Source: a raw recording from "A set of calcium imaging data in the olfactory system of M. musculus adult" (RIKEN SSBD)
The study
Two-photon GCaMP imaging in living mice of sensory neurons, their axon terminals in olfactory bulb glomeruli, and mitral/tufted cells, comparing activity during nasal airflow and during odors at several dilutions.

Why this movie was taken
It is one trial of a concentration series that also has blank and guaiacol-mixture trials. The mouse (Mouse 2 by file name) is tracheotomized; mitral/tufted cells, inferred to be dendrites in glomeruli, express GCaMP3 (brighter when calcium rises). Odor: mixture containing acetophenone, 1:900 (read from the file label; proportions unknown). Artificial sniffing, one cycle per 0.6 s (inferred). Odor time is not recorded; onset near 55 s is inferred from sampled trials of the series, offset unknown. Both panels show the same 509 x 24 µm strip, 0.66 µm per pixel. Top: fluorescence in gray. Bottom: dF/F against the 48-53 s mean; black no change, red to yellow to white increase, blue to cyan decrease. 207 frames, 0.106 s apart, each the mean of 3 scans, covering 48.0-69.8 s of a 73 s recording. No motion or bleaching correction; detector offset not subtracted. No structure is labelled.

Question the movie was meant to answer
Does mitral/tufted cell fluorescence change around odor delivery or with the sniff cycle, where along the strip, and in which direction?

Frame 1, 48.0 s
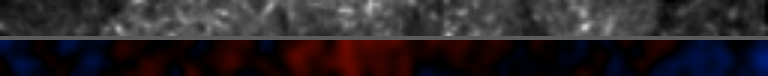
Mitral and tufted cells, the output neurons of the olfactory bulb, each send an apical dendrite into a glomerulus, where it branches into a tuft. There, axons of sensory neurons sharing one odorant receptor release glutamate onto the tufts, while periglomerular and other local interneurons inhibit them. Excitation opens calcium-permeable channels and GCaMP3 brightens; suppressed firing should dim it, if there is resting activity to lose. Because many sensory neurons also respond to airflow pressure, each artificial sniff can drive these cells without odor. The trial asks how the acetophenone-containing mixture alters that airflow-driven activity, and in which glomeruli.

The cells are now in the pre-odor state, presumably receiving only rhythmic airflow. GCaMP3 fluorescence is mottled, as expected of densely interwoven dendrites, and strong through most of the strip but weak at both ends. The dimmer breaks probably separate neighbouring glomeruli, though no boundary is labelled. Calcium signal in the middle stretch of dendrites sits modestly above its 48-53 s mean, while the dim ends sit slightly below theirs. This could be one group of tufts caught in the active phase of a sniff, but spontaneous activity, noise or slight tissue movement would look the same in a single frame.

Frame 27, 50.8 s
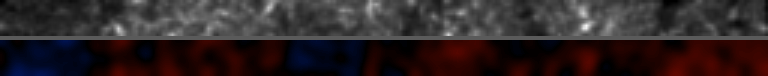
The mitral/tufted tufts are rising and falling about every 0.6 s before any odor, and they behave as separate units. The middle stretch rises and falls as a block whose edges match dim breaks in the fluorescence, as expected if one glomerulus's tufts share the same sensory input. It is high at 48.0 and 49.8 s while the flanks are near or below their mean. At 49.0 and 50.8 s it is low while much of the flanking tissue is raised, and at 49.4 s nearly the whole strip is low.

This repetition matches the inferred artificial sniff, so rhythmic airflow probably drives it. Within each cycle the right-end tufts peak first and the middle tufts last, roughly 0.15 s later. Their sensory neurons may be less sensitive to airflow, or local inhibition may delay their firing. The far left end repeats less faithfully, because slower swings are added to its weaker sniff rhythm. The dendritic texture stays in place, arguing against sideways movement, but small focus shifts remain possible.

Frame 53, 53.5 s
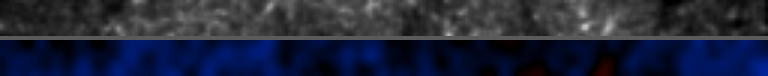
Mitral/tufted tufts are still cycling with the inferred sniff rhythm, and the near strip-wide dip at 53.5 s is its trough rather than an odor effect: the same dip, deepest at the right end, appeared 1.8 s earlier at 51.7 s. The flanks-high, middle-low pattern of 50.8 s also returns at 52.6 s.

Arranged on a 0.6 s cycle, the glomerular units seem to take turns. Tufts at the right end rise first, already raised at 53.1 s while most others are low. Most of the flanks follow, and the middle block comes last, high at 52.1 s as the right end fades. Differences in sensory input timing or local inhibition could probably stagger them like this.

Each unit completes a rise and fall about every 0.6 s, so a slower rhythm is not needed. Tufts take roughly 0.3 s to fall from peak to trough, and the strip shifts sideways by less than 0.1 µm with the cycle, so calcium is the likelier source, although focus was not measured. No sustained change has begun.

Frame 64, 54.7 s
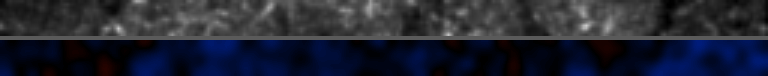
Mitral/tufted tufts complete two more cycles, still at the 0.6 s spacing of the inferred sniff. Near strip-wide troughs come at 53.5, 54.1 and 54.7 s, with rises between them.

The order of recruitment also holds. Tufts at the right end rise alone at 54.2 s. At 53.7 s, slightly later in the cycle, their neighbours across the right half are raised while the middle block is still low. By 53.9 s the middle block is high and the right end has faded. Glomeruli probably differ in when airflow input arrives, how strong it is, or how local inhibition shapes it. A uniform focus shift would not produce this stagger, though a tilting one could. The same order, right end first and middle last, appears in a blank trial of the series, so it belongs to the airflow response and not to odor.

The 54.7 s dip is therefore the ordinary trough, caught early, with the right end already at its lowest and the middle block still falling; it is not suppression by odor. No sustained change has begun.

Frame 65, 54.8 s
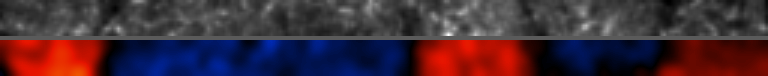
The odor has probably reached the nose, and selected glomeruli are now strongly exciting their mitral/tufted cells. Between 54.7 and 54.8 s, GCaMP3 fluorescence jumps by about 25% in tufts at the left end and in a block right of the middle, beyond the earlier sniff-linked rises. The block is roughly 80 µm wide; the left group shows at least 70 µm and is cut off by the end of the strip. Mouse glomeruli have a median effective diameter near 78 µm [PMC12686850], so each group is about one glomerulus. This fits odor-activated sensory neurons sharing one receptor releasing glutamate onto its tufts.

Right-end tufts also rise, but they rose alone 0.6 s earlier at 54.2 s, so airflow may contribute. That timing suggests the odor arrived with the inhalation phase of a sniff.

The long stretch left of the middle and the patch between the two right-hand groups stay below their mean. That is still their ordinary trough, so odor-evoked inhibition is not yet shown. Such sharply bounded rises beside unraised neighbours are hard to explain by a focus shift, but whether they persist remains to be seen.

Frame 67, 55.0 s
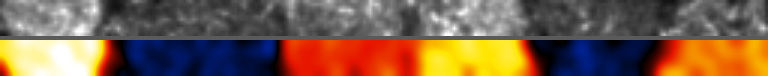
The odor response is growing and recruiting another glomerulus. Tufts at the left end, in the block right of the middle and at the right end brighten at each step from 54.8 to 55.0 s, as expected if continuing glutamate release drives calcium entry faster than GCaMP3 signal decays. The dendritic texture brightens in place, which further argues against a focus shift.

Tufts just left of the middle go from below their mean at 54.8 s to barely raised at 54.9 s and clearly raised at 55.0 s. Their delay of about 0.1 s may reflect receptors less sensitive to this mixture, early local inhibition, or their usual later sniff phase. The long stretch that looked like one low unit at 54.8 s therefore contains at least two, meeting at a sharp edge.

The left part of that stretch and the patch between the right-hand groups stay low. At a similar phase, near 53.7 s, the right half was raised, so interneurons may now be suppressing that patch's airflow response. One sniff cannot establish this.

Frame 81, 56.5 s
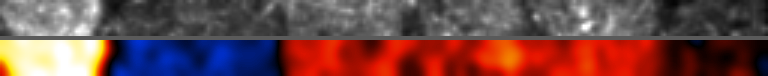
The mixture response now splits into time courses that differ by glomerulus. Comparing 55.9 with 56.5 s, about one sniff apart, removes most of the sniff effect. Left-end tufts stay strongly active but have already lost about a fifth of their 55.4 s peak. The block right of the middle, strong through 55.7 s, has faded to a modest rise, and right-end tufts, which peaked near 55.3 s, are almost at baseline. Receptor adaptation, weakening glutamate release or building inhibition could end these responses. Tufts just left of the middle remain raised, waxing and waning as sniff-timed input would predict.

In the patch between the right-hand groups, the early low gives way to delayed excitation, rising sharply by 55.7 s, dipping, then strengthening by 56.3 s. Weaker odor input summing over sniffs, or release from inhibition, could explain this.

The long left stretch stays below its mean throughout the sniff, nearing it only around 55.6 and 56.3 s. In a blank trial this stretch slightly brightens at this time, so weaker airflow is an unlikely cause; inhibition by local interneurons, or odor suppression of its sensory neurons, fits better.

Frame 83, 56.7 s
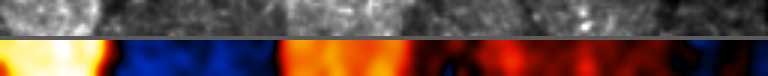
Odor-driven tufts are now moving in opposite directions within one sniff. Those just left of the middle brighten steadily from 56.5 to 56.7 s, so renewed glutamate input is probably driving calcium entry. Tufts across the right half fade, except for two narrow foci that probably mark more active dendrites.

This reverses the pre-odor order. At a similar phase, near 53.7 s, the right half was raised and the middle block low. The odor seems to have advanced the middle-left tufts by about 0.1 s within the sniff, perhaps because stronger sensory input brings them to threshold sooner. Right-end tufts fail to rise at 56.6 s, the phase at which they rose at 54.2 and 54.8 s, so adaptation or inhibition probably curbs them. The fade of the patch between the right-hand groups may be only the trough of its own rhythm.

Left-end tufts stay strongly active while slowly declining, with little sniff ripple. The adjoining long stretch remains below its mean while its neighbour rises, supporting glomerulus-specific inhibition over a shared focus shift.

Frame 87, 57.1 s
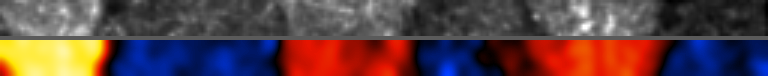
The mitral/tufted tufts are taking turns within a sniff. Those just left of the middle hold their peak to 56.8 s, then fade through 57.1 s, while those in the patch between the right-hand groups brighten from 56.7 to 57.0 s and then level off. After its rises near 55.7 and 56.3 s, this patch peaks again about one cycle later, so sniff-timed odor input probably drives it at a later phase, and its low at 56.7 s was a trough between sniffs.

Much of the block right of the middle, strongly excited at onset, now falls below its mean, as do the right-end tufts. Lateral or feedback inhibition, or reduced sensory input after adaptation, could explain this.

The long left stretch approaches its mean at 56.8-56.9 s, then dims again, so some sniff-linked drive probably survives its suppression. Left-end tufts lose about a fifth of their signal in these 0.4 s, continuing the decline that followed their early peak, so their excitation is already failing. Opposite changes in adjoining units argue against a uniform focus shift.

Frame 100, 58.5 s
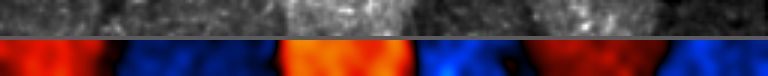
The strongest odor response keeps fading while other glomeruli fire with each sniff. Left-end tufts, declining since 55.4 s, lose about 70% of their remaining rise between 57.3 and 58.5 s. These times are two cycles apart, so sniff phase cannot explain the loss. Receptor adaptation, transmitter depletion or presynaptic inhibition could weaken their sensory input, letting GCaMP3 decay. Odor removal alone fits poorly, because tufts just left of the middle are nearly as bright at 58.5 as at 57.3 s.

Those middle tufts still alternate with the patch between the right-hand groups, which reaches its troughs when they are high, at 57.3 and 58.5 s. Fixed differences in input latency or mutual inhibition could keep them out of step.

The long left stretch reaches about its mean at 57.4 and 58.1 s, dipping between, so its sniff-linked drive clearly survives suppression. The block right of the middle and the right-end tufts stay below their means throughout, now a sustained post-excitatory depression rather than a brief trough, and their sniff rhythm has almost vanished.

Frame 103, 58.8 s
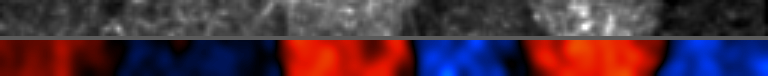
Mitral/tufted tufts fire through another sniff in the same order, with the glomerular units handing activity along. Those just left of the middle peak at about 58.6 s. The long left stretch briefly reaches its mean at 58.6-58.7 s, then dims, and the patch between the right-hand groups climbs through 58.8 s, fastest between 58.6 and 58.7 s. The sequence of 56.7-57.0 s thus recurs three inferred cycles later, favouring sniff-locked input. The patch starts rising while the middle tufts are still at peak, so input latency probably explains the alternation better than simple release from mutual inhibition, although GCaMP3's lag blurs the order.

Left-end tufts fade further at each step, probably as sensory drive fails, though a sniff trough may contribute.

The block right of the middle and the right-end tufts barely change as neighbours swing. Their sniff modulation seems nearly lost, as expected if sustained inhibition or weak input keeps them close to silent.

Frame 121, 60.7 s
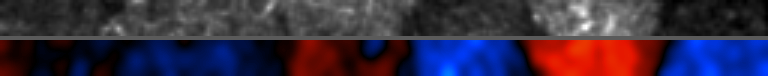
The mixture response has split: two glomerular units still fire with each sniff, while the others are quiet or suppressed. Tufts just left of the middle are high at 59.1, 59.7 and 60.4 s, when the patch between the right-hand groups is low, and the order reverses at 59.4, 60.1 and 60.7 s. Three more cycles out of step support repeated sensory input with different latencies. The middle-left response is nevertheless running down, since its peaks fall from about 45 to 37% above its mean and its troughs sink from 19 to 7%; adaptation of its sensory neurons or growing inhibition could explain this.

Left-end tufts return almost to baseline by 60.7 s, so the excitation that began at 54.8 s is nearly spent. The block right of the middle and the right-end tufts stay depressed and almost flat. The long left stretch partly exceeds its mean at 60.4 s, having only reached it at a similar phase near 58.6 s, so its inhibition may be easing.

Within the middle group, one small spot weakens at successive peaks and falls below its mean at 60.7 s while surrounding tufts stay raised. Dendrites sharing a glomerulus probably differ in drive or local inhibition.

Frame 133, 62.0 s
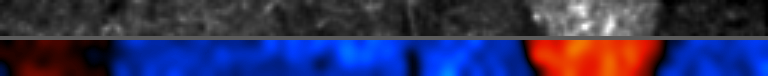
The mitral/tufted tufts just left of the middle abruptly lose their odor-driven firing, while those in the patch between the right-hand groups become more strongly excited. The middle group reaches only a weak rise near 60.8 s, misses the peak due at about 61.0 s, is mostly below its mean by 61.1 s and sinks further through 62.0 s without any sniff ripple.

The patch dips at 60.9 s as expected, then peaks at 61.2 and 61.8 s. Its swing within each sniff, about 20-25%, is unchanged; the whole rhythm rides on a higher calcium level. So sniffing continues, and the patch gains added excitation or loses inhibition.

Odor removal about 6 s after onset probably explains the switch. Four odor trials of the series, this one included, change abruptly near 61 s, although valve timing is unrecorded. The middle tufts would then lose their sensory drive and be left inhibited or adapted. The patch falls after 61 s in the other three odor trials, so its rise here is an off-response of this stimulus, perhaps through disinhibition. The long left stretch also dims, so its easing inhibition did not last. Left-end tufts only flicker slightly above baseline.

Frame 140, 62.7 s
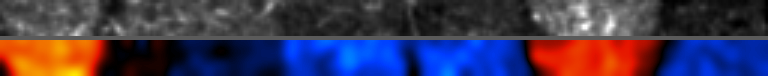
The left-end mitral/tufted tufts begin sniff-timed firing far stronger than any they showed before odor. They rise from near baseline to a peak at 62.2 s, sink by 62.5 s, then jump much higher, to about 50% above their mean at 62.7 s, about one sniff later; their pre-odor swings were under 10%. Their dendritic texture brightens in place. Renewed glutamate release from sensory neurons recovering from adaptation, or eased inhibition, could explain this. It fits odor removal near 61 s. A dilute guaiacol trial of the series shows a similar growth at this time and the blank does not, so it is probably an after-effect of odor.

The adjoining long left stretch follows the same rhythm, approaching its mean at 62.2 s and partly exceeding it at 62.7 s, so its inhibition may again be easing. The patch between the right-hand groups stays strongly excited but peaks at 62.4-62.5 s, preserving its later phase.

The tufts just left of the middle, the block right of it and the right-end tufts remain depressed and nearly flat. Because sniffing evidently continues, their silence probably reflects local inhibition or sensory neurons still refractory to airflow.

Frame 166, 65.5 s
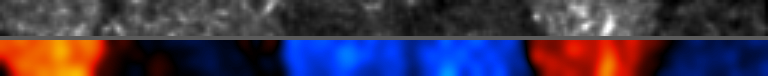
The right-end mitral/tufted tufts are regaining airflow-timed activity after about 6 s of near-flat depression. Small pulses appear at 63.2 and 63.9 s and grow with each sniff, bringing these tufts about to their mean at 64.5 s and slightly above it at 65.0 s, with dips between. The 65.0 s rise falls 17 cycles after 54.8 s, their usual early phase, so their sensory neurons are probably recovering from adaptation, or inhibition is lifting.

Left-end excitation is building across sniffs: its peaks climb from about 53% at 62.8 s to nearly 90% at 65.1 s. The long left stretch also climbs, its peaks exceeding its mean from 63.5 s on with dips between, so its suppression is easing.

The patch between the right-hand groups keeps its late sniff rhythm while its calcium level falls, with peaks sinking from about 44 to 31% and troughs from about 26 to 12%. One narrow dendritic focus outlasts its neighbours. Its off-response is probably decaying as its extra drive fades. Tufts on both sides of the middle remain depressed, with only a faint ripple returning to the left group, so recovery is glomerulus-specific.

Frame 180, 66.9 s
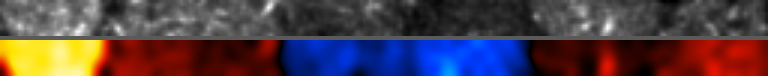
The right-end mitral/tufted tufts are regaining airflow-timed excitation as the neighbouring patch's prolonged response fades. One cycle apart, right-end tufts rise at 65.7 s, dip below their mean at 66.0 s and rise again at 66.2 s. They climb well above the mean by 66.9 s, brighter than at the similar phase of 65.7 s, so inhibition is probably lifting or their sensory neurons are recovering.

The patch still peaks at 66.0 s, preserving its later phase, but its next peak near 66.5 s is only about half as high. Falling sensory drive or returning inhibition could explain this; its narrow dendritic focus persists, probably because that dendrite is more excitable or more strongly driven.

Left-end tufts swing strongly, peaking at 65.8, 66.4 and 66.9 s at about 90% above their mean, with troughs near 50%, so the build-up has slowed to a crawl. The long left stretch follows their rhythm, now swinging from about its mean to some 15% above it. Tufts on both sides of the middle remain depressed, though the left group's sniff-timed ripple is growing as it eases upward.

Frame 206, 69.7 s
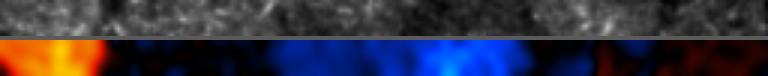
The glomerular units finish the trial at different stages of recovery, while sniff-linked activity continues. Right-end mitral/tufted tufts regain strong excitation: their rises at 68.7 and 69.3 s exceed that at 66.9 s, at a similar sniff phase. Airflow input is probably returning as adaptation or inhibition lifts. The neighbouring patch moves the other way, slightly raised at 67.9 s but near or below its mean at 69.7 s, three cycles later, so its prolonged excitation is nearly spent.

Tufts just left of the middle now pulse with every sniff, coming within about 3% of their mean at 68.2, 68.8 and 69.5 s and sinking to about 15% below it between. Their phase is again late, as before odor, so ordinary airflow drive has probably returned over a lower calcium level.

Left-end tufts keep swinging with steady peaks near 100%, and the long left stretch swings above its pre-odor range, so its suppression is gone. The block right of the middle stays flat, about 25% below its mean, some 12 s after its onset excitation ended. Lasting inhibition or refractory sensory input could explain this. Drift is unlikely, because its neighbours recover and the same block stays near its mean in a blank trial.

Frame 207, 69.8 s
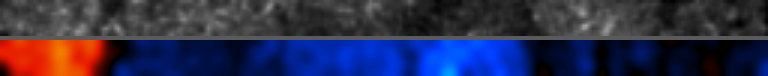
The mitral/tufted tufts sink further into the quiet part of a sniff, and the next rise does not arrive before the recording ends. In one 0.1 s step, left-end tufts weaken while staying strongly raised, the long left stretch slips from about its mean to below it, and the right end loses its small rise. In earlier sniffs the right-end and left-end tufts, which lead each cycle, were already climbing at this phase; now both keep falling, about 30-35% below where they stood one cycle earlier. The middle-left tufts and the patch, which peak later, sit where expected. This pattern suggests a delayed, weakened or stopped sniff rather than renewed inhibition, though it rests on a single frame and airflow was not recorded.

The block right of the middle barely changes, as expected of dendrites with little remaining sniff drive.

Across the trial, the mixture probably excited some glomeruli and suppressed others, then left a lasting imbalance: left-end tufts remain above their pre-odor level while the middle units remain below theirs. Drift is an unlikely cause, because fluorescence in a blank trial ends within about 5% of its pre-odor mean.

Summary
Mitral/tufted cells receive glutamate from sensory axons in glomeruli, while local interneurons inhibit them; GCaMP3 reports the resulting calcium. From 48.0 to 54.7 s, six tuft groups cycled every 0.60 s with staggered phases, the right end first and the middle last, as airflow-driven input would predict.

At 54.8 s, probably as odor arrived, tufts at the left end, right of the middle and at the right end brightened abruptly. Those just left of the middle joined by 55.0 s, and the patch between the right-hand groups by 55.7 s. The long left stretch stayed mostly below its mean, probably inhibited.

Responses then diverged. The left end faded steadily from 55.4 s. The block right of the middle and the right-end tufts were depressed by 57.1 s and lost their sniff rhythm, while the middle-left tufts and the patch alternated within each sniff until about 60.7 s. Around 61 s the middle-left tufts fell below baseline and the patch rose to a higher level with its rhythm intact. From 62.2 s left-end tufts developed sniff-timed firing far stronger than before odor, and right-end pulses returned from about 63 s. By 69.8 s the right end and patch were near baseline, left-end tufts remained raised and both middle units depressed.

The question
The movie largely answers this. Mitral/tufted fluorescence clearly changes near the inferred odor onset, in both directions and by sharply bounded, glomerulus-sized units. The 54.7-55.0 s frames show three groups rising and a fourth joining; 58.5 s shows strong excitation just left of the middle beside depressed neighbours; 62.7 s shows that middle-left group reversed to below baseline. A blank trial rises by only about 10-13% near 55 s in some units and ends within about 5% of baseline, so odor, and not airflow switching or bleaching, probably causes the large changes.

Sniff-cycle modulation is present before odor in every unit, in the blank as well, but airflow was not recorded. It nearly vanishes in the block and right end during odor and grows at the left end afterward. Sideways drift is negligible. Focus was not measured, and single trials cannot separate synaptic inhibition from weaker sensory input.

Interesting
1. Near 61 s, middle-left tufts lose their firing as the right-hand patch becomes more excited, and the left end soon fires with each sniff. All four odor trials examined change abruptly near 61 s, so odor removal about 6 s after onset is likely. The patch falls after that time in the other three, so its rise here may be disinhibition particular to this stimulus. Record valve timing, vary odor duration and block GABA receptors locally.

2. The block right of the middle stays depressed from about 57 s to the end, while right-end tufts, also excited at onset, recover. The block also ends depressed in the other odor trials but not in the blank, so drift or bleaching is unlikely. Adaptation or inhibition may recover at different rates by glomerulus. Image sensory terminals and tufts together in longer recordings.

3. Odor advances the middle-left tufts by about 0.12 s within the sniff and delays the patch by about 0.16 s, which produces their alternation. The middle-left tufts return near their original phase by the end, while the patch stays late; the blank shows no such shift. Under artificial inhalation, mitral/tufted cells are known to vary widely in latency [PMC6597857]. Whether input latency or local inhibition shifts them is a guess. Record airflow, scan faster, vary concentration and silence periglomerular cells.

